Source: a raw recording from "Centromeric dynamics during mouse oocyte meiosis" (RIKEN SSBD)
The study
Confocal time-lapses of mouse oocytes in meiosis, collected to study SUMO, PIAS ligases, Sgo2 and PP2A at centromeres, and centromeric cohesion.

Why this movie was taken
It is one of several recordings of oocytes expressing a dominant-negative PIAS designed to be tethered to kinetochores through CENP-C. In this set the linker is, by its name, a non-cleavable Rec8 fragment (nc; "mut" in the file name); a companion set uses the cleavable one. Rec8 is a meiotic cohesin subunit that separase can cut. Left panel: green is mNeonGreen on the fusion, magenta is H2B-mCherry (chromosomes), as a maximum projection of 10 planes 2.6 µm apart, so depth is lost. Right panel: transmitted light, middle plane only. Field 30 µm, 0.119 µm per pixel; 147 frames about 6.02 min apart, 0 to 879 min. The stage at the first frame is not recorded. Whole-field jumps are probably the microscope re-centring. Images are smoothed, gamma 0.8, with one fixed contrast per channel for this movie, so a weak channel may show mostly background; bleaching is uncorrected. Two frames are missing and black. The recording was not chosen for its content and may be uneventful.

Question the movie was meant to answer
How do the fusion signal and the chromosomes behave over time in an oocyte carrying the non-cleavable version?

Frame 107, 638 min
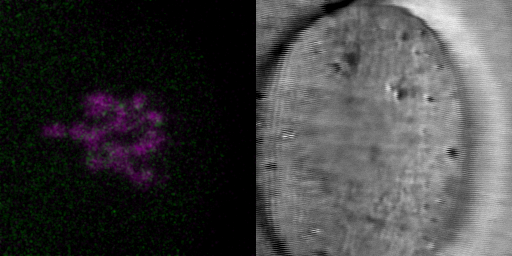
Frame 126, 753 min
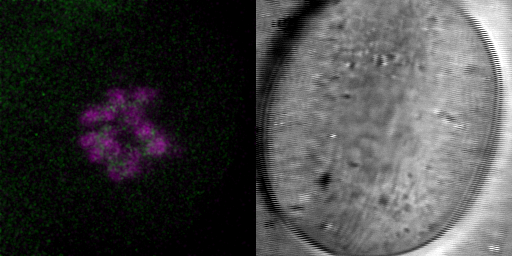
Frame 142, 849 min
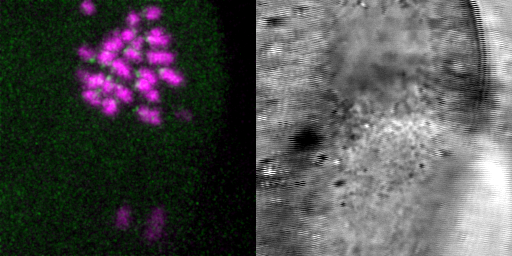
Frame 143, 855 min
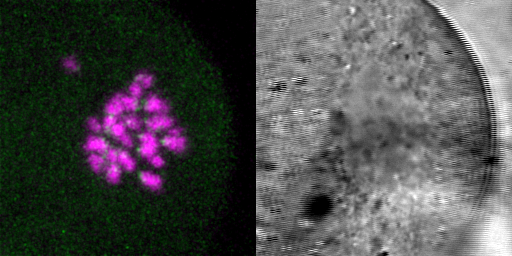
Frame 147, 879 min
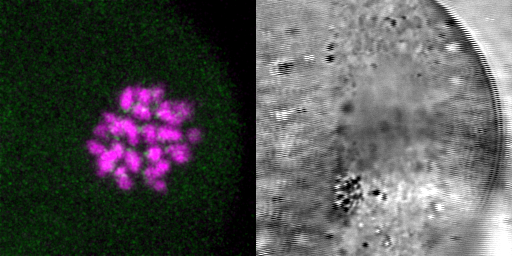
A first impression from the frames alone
The polar body appears to build a bipolar, metaphase II-like spindle with chromosomes left at both poles. Seen: a central group is repeatedly flanked by one or two bodies about 8-12 µm away on opposite sides (650, 674, 722, 801 and 825 min), and by 825-843 min it becomes a narrow bar. From 807 min, transmitted-light striations run parallel to the line joining the outliers. Established: first polar bodies often degenerate or keep a disorganised chromosome mass, though some can assemble a spindle. Inference: a large polar body inherits enough cytoplasm to sustain CDK1 activity and spindle assembly, so cell size may set whether it stays meiotically competent. The spindle is unlabelled.

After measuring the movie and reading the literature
Polar body chromosomes form a turning, then steady, plate
In one mouse oocyte the chromosomes of the cast-off polar body lined up in a plate with a few left at two opposite ends, and the figure changed direction for over an hour before settling, which suggests a spindle, although the spindle itself was not labelled.

The spindle was not imaged, and this is one polar body; both limits come before everything else.

After meiosis I (about 385-391 min) the microscope follows a lobe some 25-27 µm wide, most likely the first polar body. Its chromosomes are scattered for two hours, then compact into one group from about 644 min with a few left outside.

What follows is orderly. Taking the two largest bodies far from the group, without choosing by angle, 12 of 17 frames (107-123) can be tested and in 11 of the 12 the bodies lie on opposite sides on a line roughly perpendicular to the plate. Later, 4 of 5 frames (134-140) do so. The same rule gives 1 of 8 before compaction and 0 of 52 in the L10 polar body. Two frames fail (119, 135), and ten (124-133) cannot be tested, because only round views are seen. Five of the eight early frames are also roughly in line, so the perpendicular plate, not the line, is the informative part. A plate seen from the side and from the end, with unequal bodies left at both ends, is what chromosomes stranded at two spindle poles should give.

The figure changes direction, in successive side views by up to about 100°, and is steady after 800 min. Its plate steps have a median of 45° per frame, from only five pairs, against 4-5° in three oocyte plates. Did the whole polar body roll? Its texture matched best unrotated in 4 of 5 turns, but the correlations were weak and steady pairs did little better; rolling out of the plane cannot be tested.

Transmitted light helps only late. From about 801 min striations run along the axis in the lower half, at 3.2-5.2 times the mean power; the upper half is not clearly above its surroundings, and before 800 min striations do not follow the axis. The maximum projection hides depth, so bodies in line may lie at different heights; smoothing and line artefacts could imitate striations but not the alternating chromosome views.

I infer a bipolar spindle at about 0.8. That cell size sets competence is untested (0.2). Off-plate chromosomes also occur in the oocytes' own metaphase II, so the fusion may be their cause. The record is silent and the source paper was not found. The nearest opened paper, PMC4074394, already shows large polar-body-like halves acting as metaphase II cells; what remains is a live case and its changing direction.

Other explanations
(a) Chance alignment in projection: against, 11 of 12 frames against 1 of 8 and 0 of 52 with the same rule; for, 5 of 8 early frames are also roughly in line and a projection hides depth; 0.1. (b) Whole polar body rolling rather than the figure turning inside it: in-plane texture test best at 0° rotation in 4 of 5 turns of 18° or more, and r at the figure's own turn lower (0.09-0.13 against 0.15-0.19); but correlations are weak, steady frames give 0° in only 3 of 6, fixed image lines favour 0°, and out-of-plane rolling is not testable; 0.3 for the turning. (c) Second division of the polar body: the central group does not split and flanking bodies are there from compaction; 0.05. (d) Striations optical or from compression: for, fixed lines near 80-85° earlier; against, enrichment on the axis late; 0.3 for striations alone. (e) The lobe is the oocyte: a larger cell with a brighter plate is entered at frames 141-147; 0.05.

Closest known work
Nearest opened: PMC4074394. DMSO-matured mouse oocytes gave large polar bodies and 2-cell-like metaphase II; after sperm injection each half extruded a second polar body. Same: the smaller partner acts as a metaphase II cell. Differs: DMSO, near-equal halves, no live view in the passages read. Left as new: a live view of plate, stranded bodies at both ends and changing direction, in one polar body. PMC6168559 (opened): large polar bodies in Mos-depleted (49%) and control (14%) oocytes; passages read concern asymmetry, not later fate. PMC3179692 (opened): polar bodies destined for degeneration. PMC8629431, PMC8013787 (opened for passages): no polar-body spindle in the passages read. PMC8448345 (abstract only): the oocyte's metaphase II spindle is actively kept parallel to the cortex. Recalled, not tested: first-polar-body chromosomes can support development after transfer, and polar bodies can hold a spindle.

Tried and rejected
Whole-disc structure tensor: dominated by image lines, only partial agreement even in oocyte controls. Automatic lobe width: failed in four of nine frames; 25-27 µm is from the others. Random-placement probability: withdrawn, frames selected and dependent; replaced by the unselected count. Texture rotation test: recovers an artificial 40° turn but is weak on real pairs. A three-frame repeat of direction: not claimed (aliasing possible, breaks at frame 122). Chromosome counts from H2B fractions: not claimed.

